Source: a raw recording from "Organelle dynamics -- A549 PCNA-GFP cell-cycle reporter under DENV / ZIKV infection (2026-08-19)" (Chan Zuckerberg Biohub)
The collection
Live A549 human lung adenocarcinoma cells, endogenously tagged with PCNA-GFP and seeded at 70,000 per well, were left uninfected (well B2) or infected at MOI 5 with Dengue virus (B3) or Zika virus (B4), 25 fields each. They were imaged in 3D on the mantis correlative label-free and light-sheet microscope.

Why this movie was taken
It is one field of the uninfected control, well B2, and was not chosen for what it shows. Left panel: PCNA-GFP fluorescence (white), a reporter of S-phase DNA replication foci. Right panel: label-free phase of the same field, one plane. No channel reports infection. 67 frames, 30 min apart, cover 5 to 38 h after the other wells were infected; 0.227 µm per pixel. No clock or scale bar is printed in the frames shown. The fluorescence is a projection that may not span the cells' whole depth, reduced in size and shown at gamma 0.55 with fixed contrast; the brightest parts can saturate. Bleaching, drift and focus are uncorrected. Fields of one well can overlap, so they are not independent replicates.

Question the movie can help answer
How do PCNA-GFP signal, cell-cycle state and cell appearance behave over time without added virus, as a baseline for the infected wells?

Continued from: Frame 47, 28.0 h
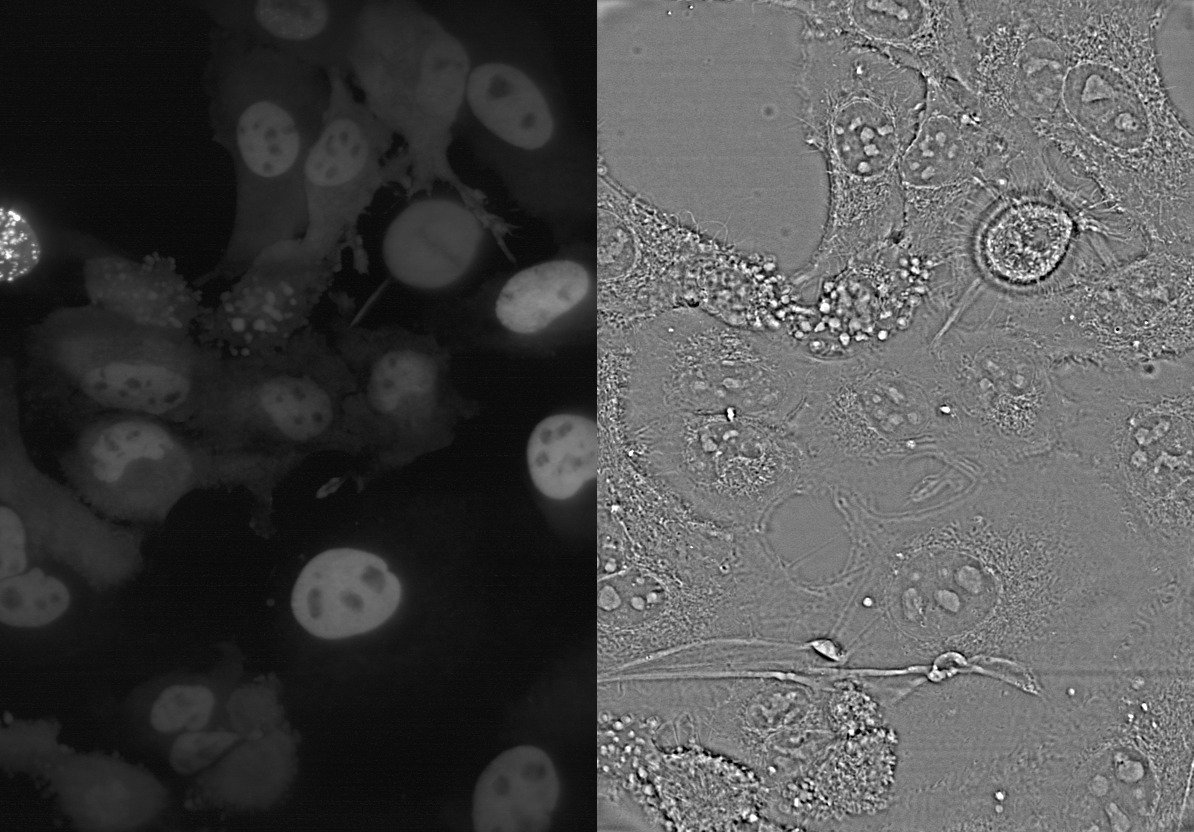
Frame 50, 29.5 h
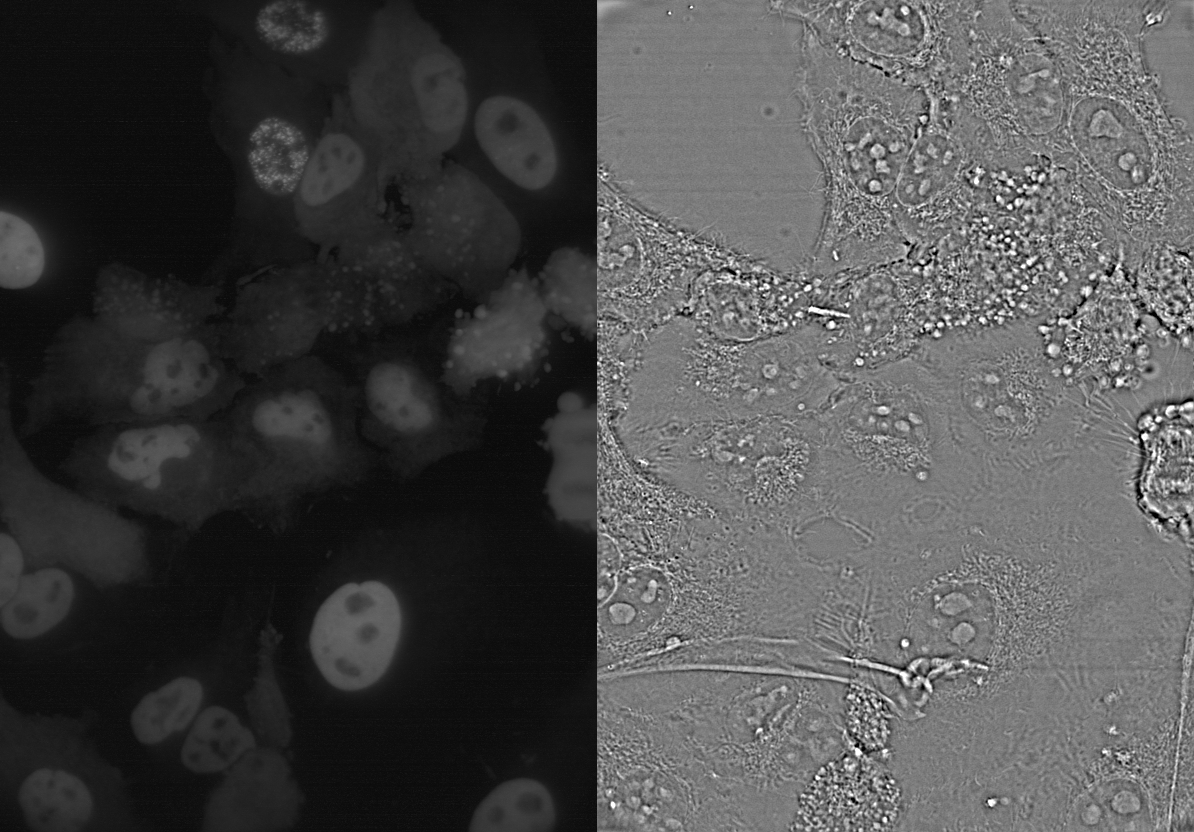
The island's G2 cohort keeps dividing as some daughters re-enter S phase. The cell in metaphase at 28 h is two blebbing daughters by 28.5 h. A bright right-hand neighbour loses its nuclear boundary and shows a faint dark bar at 28.5 h, is splitting by 29 h and is two blebbing cells by 29.5 h. The rightmost cell retracts at 29 h and shows two chromosome-like bands by 29.5 h, consistent with anaphase. These last two spent about 3.5 to 5 h in G2, longer than most of the cohort, so cells that left S together have spread out again.

Two upper nuclei load PCNA: the topmost by 28.5 h, another from 29 h, both as clustered foci. The second is a followed daughter of the uppermost 22.5 h mitosis, its nucleus re-formed by 23.5 h, so its G1 lasted only about 5.5 h. The topmost, first seen at the field's upper edge by 25 h, may be its sister. The older daughters remain without foci after about 13 h.

The left-edge cell clears most of its late-S clusters within 30 min, leaving a few specks. The slow lower cell's two nuclei regain nucleolar gaps, but the adjoining body shows no distinct nucleus, weakening the three-nuclei suspicion.

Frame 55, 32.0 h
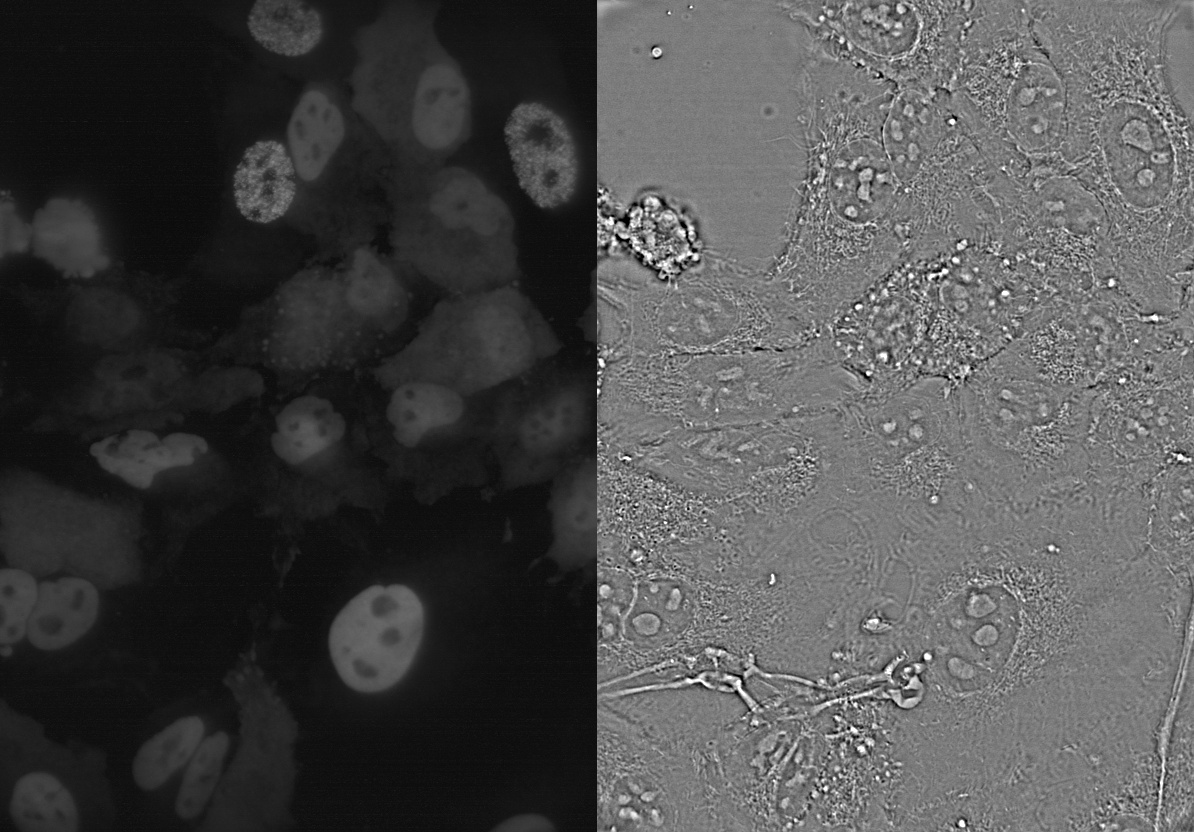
The long-diffuse top-right cell finally enters S phase, going from smooth PCNA to clustered foci between 29.5 and 30 h. It was therefore in a G1 of at least 24.5 h, a very long delay rather than a permanent arrest. Its foci become finer and denser by 32 h, as do those of the two earlier re-entrants, again fitting clustered-then-fine early progression. The visible older daughter remains without foci about 15.5 h into G1.

The left-edge cell is still nuclear at 31 h. At 31.5 h it is rounded, with PCNA throughout and a dark bar across it, consistent with a metaphase plate, and at 32 h it is two blebbing bodies. Only specks of its late-S foci remained from 28.5 h, so its G2 lasted roughly 2 to 3 h.

The newest island daughters flatten and lose most blebs, but their nuclei emerge only faintly from PCNA-rich cytoplasm, so import probably takes hours.

The slow lower cell's adjoining body flattens with uniform PCNA and still shows no nucleus, perhaps an anucleate fragment beside a binucleate cell. No clear death is visible.

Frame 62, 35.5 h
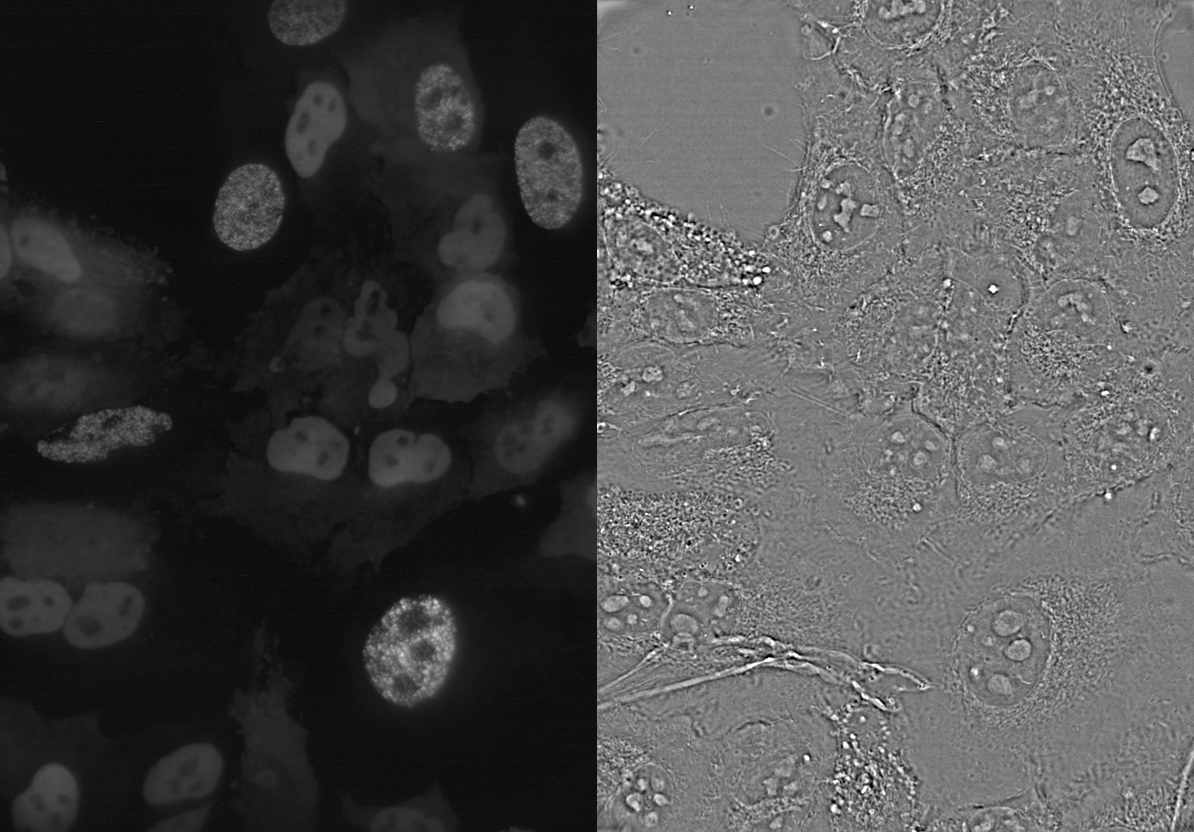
Daughters born in this field cross into S phase, some sisters close together. The lower older daughter, partly in view at the bottom edge, holds smooth PCNA at 34 h and foci by 34.5 h; its sister, the large lower nucleus, is smooth until 35 h and brightly clustered by 35.5 h. Both G1s lasted about 18 to 19 h. Sister G1 lengths also correlate in RPE1 cells (PMC5364389). An elongated left-hand nucleus, a daughter of the edge cell, shows foci by 33.5 h, about 6.5 h after re-forming and after dimming in a way that may reflect focus. A daughter of the other 22.5 h mitosis loads foci by 35 h, a G1 of about 11 h. Uninfected G1 thus varies more than threefold among followed daughters. The earlier three re-entrants keep fine, dense foci.

The left-edge daughters flatten, and one shows a distinct nucleus by 34 h, about 2 h after splitting. Other young island nuclei also emerge from PCNA-rich cytoplasm, consistent with import. One grows deeply lobed, with a ring-like end and a rounded bulb on a thin neck that swells by 35.5 h, possibly from uneven envelope re-formation or cytoskeletal squeezing. Severe nuclear distortion therefore also occurs without virus.

The lower body of uniform PCNA shows no full-sized nucleus, but from 34.5 h it holds a small PCNA ring about 4 µm across, possibly a micronucleus. No clear death is visible.

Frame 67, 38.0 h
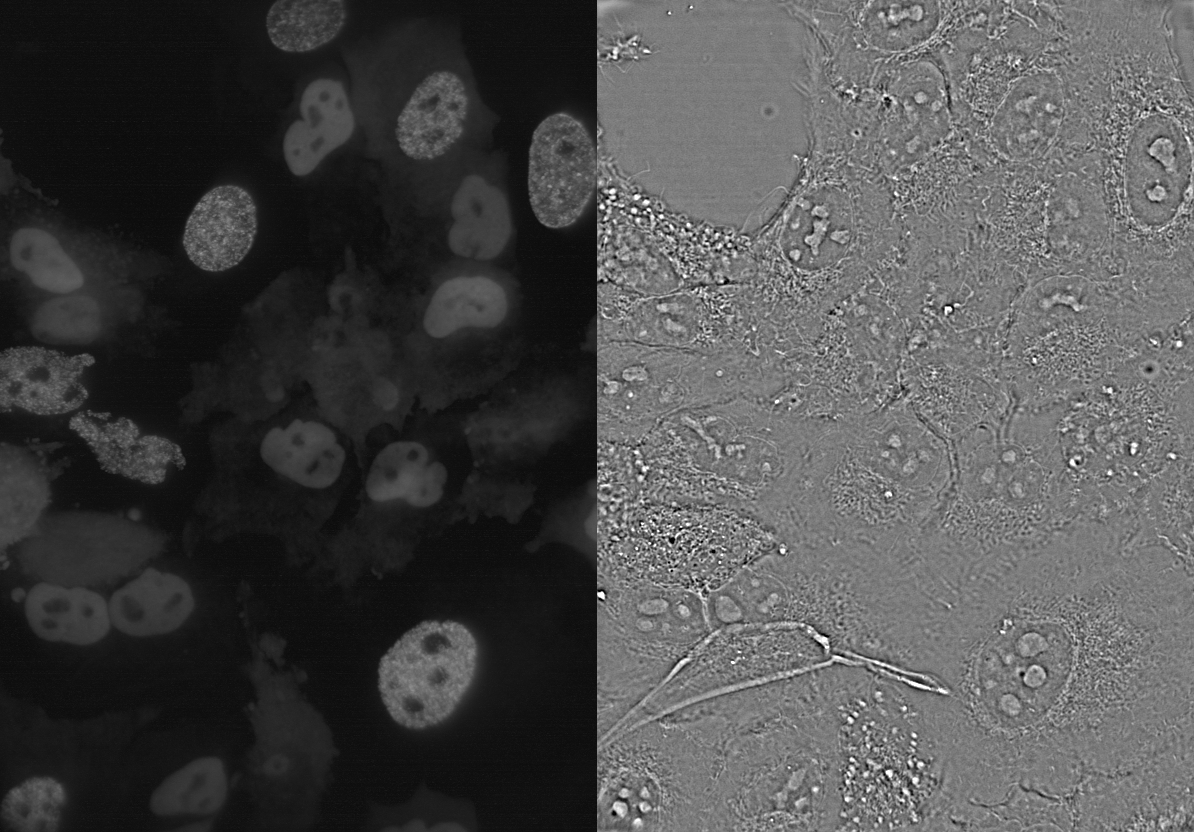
More cells enter S phase while others lose nuclear PCNA contrast, a reminder that nuclear fading also happens without added virus. A dim left-hand nucleus, sister of the elongated left-hand one, gains bright, scattered foci between 35.5 and 36 h, about 2.5 h behind it, and these become denser by 38 h; the bottom-left nucleus turns punctate by about 37 h. The large lower nucleus, bright and clustered at 35.5 h, becomes fine and even over the next 2.5 h, again supporting clustered-then-fine as early S progression; the upper re-entrant follows.

The lobed island nucleus loses its outline from 37 h, its bulb fading last, after its left neighbour. These cells stay flat, arguing against mitosis. Overall PCNA over the pair barely changes while the cytoplasm rises toward nuclear level, which favours leakage through a ruptured envelope. The right-hand nucleus fades by 38 h, but there total PCNA falls by about a third while nucleoli stay visible in phase, so leaving the projected depth fits better.

At the left edge, a bright, diffuse body appears by 37 h, possibly a mitotic cell. A vesicle-rich body nearby, now largely in view, also shows uniform PCNA and no nucleus. The lower nuclei left by the slow division remain without foci. The body beside them has no full-sized nucleus, but its PCNA ring has grown to about 6 µm. No clear death is visible.

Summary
PCNA-GFP follows the clamp through the cell cycle: diffuse nuclear PCNA in G1, foci in S, a bright smooth nucleus in G2, and release into the cytoplasm at nuclear envelope breakdown. At 5 h most island cells were in G1. Most loaded PCNA between 8 and 10.5 h. Foci were clustered at first, then fine and dense, then coarse and separated, probably at late-replicating heterochromatin. In HeLa cells early foci look small and diffuse (PMC3447815), so the clustered start may be specific to these cells or this projection. The last clusters usually cleared within about 30-60 min as the nucleoplasm brightened, probably from clamp unloading. The uppermost replicator spent about 12.5 h in S and the lobed nucleus 15.5 to 16 h, and the island's replication wave ended by 24.5 h.

The bottom flat cell divided first, at 15.5 to 16.5 h, with a plate-like bar already at 15.5 h. About eleven more mitoses followed from 22.5 to 32 h, with rounding or retraction, then blebbing and spreading. Daughters regained nuclear PCNA over hours, consistent with import. From 28.5 h cells entered S again one by one, so the early alignment was lost. Margins spread and the lower gaps closed, leaving a denser sheet.

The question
Partly. The movie clearly shows normal sequences: G1 to S (7.5-10.5 h), late S to G2 (11-11.5, 19-24.5 h), and mitosis with daughter recovery (15.5-17, 22.5-32 h). Without virus, S lasted about 12 to 16 h where both ends were seen and G2 about 1.5 to 5 h. Blebbing, retraction, faint nuclei after division, cytoplasmic PCNA and nuclear distortion all occur here, so none alone indicates infection. No clear death was seen, although two vesicle-rich bodies, one lower and one at left, lack a full-sized nucleus at 38 h and are unexplained. Cell-cycle fractions shift with time, so infected wells need time-matched comparison. This is one field with few cells, some uncertain tracks and uncorrected bleaching and focus; it cannot show a viral effect or give population rates.

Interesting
1. G1 length is very variable, but some sisters resemble each other. A daughter of the uppermost 22.5 h mitosis re-entered S after about 5.5 h, the edge cell's daughters after about 6.5 and 9 h, one from the other 22.5 h mitosis after about 11 h, both daughters of the first division after 18 to 19 h, and the top-right cell after at least 24.5 h. In RPE1 cells, p21 and DNA damage passed on from the mother shape sister G1 length and arrest (PMC5364389); the same could apply here. Confidence is fairly high for the timings, low for the cause. Test by tracking all fields with a CDK2 sensor and p21 staining.

2. The slow lower mitosis (25-26.5 h) held a plate-like bar at 25.5 and 26 h, then left two adjoining nuclei beside a PCNA-filled body without a full-sized nucleus. From 34.5 h that body holds a PCNA ring that grows from about 4 to 6 µm, possibly a micronucleus. It could be failed cytokinesis with a nearly anucleate fragment. Confidence is low to moderate. Test with membrane and DNA labels in 3D.

3. Some flat interphase cells lost nuclear PCNA contrast at 37 to 38 h. Over the severely lobed nucleus and its neighbour, total signal held while the cytoplasm brightened, which favours envelope rupture; over the right-hand cell total signal fell, which favours the nucleus leaving the projected depth. Confidence is low. Test with full z-stacks, an NLS reporter and a cGAS or BAF rupture marker.

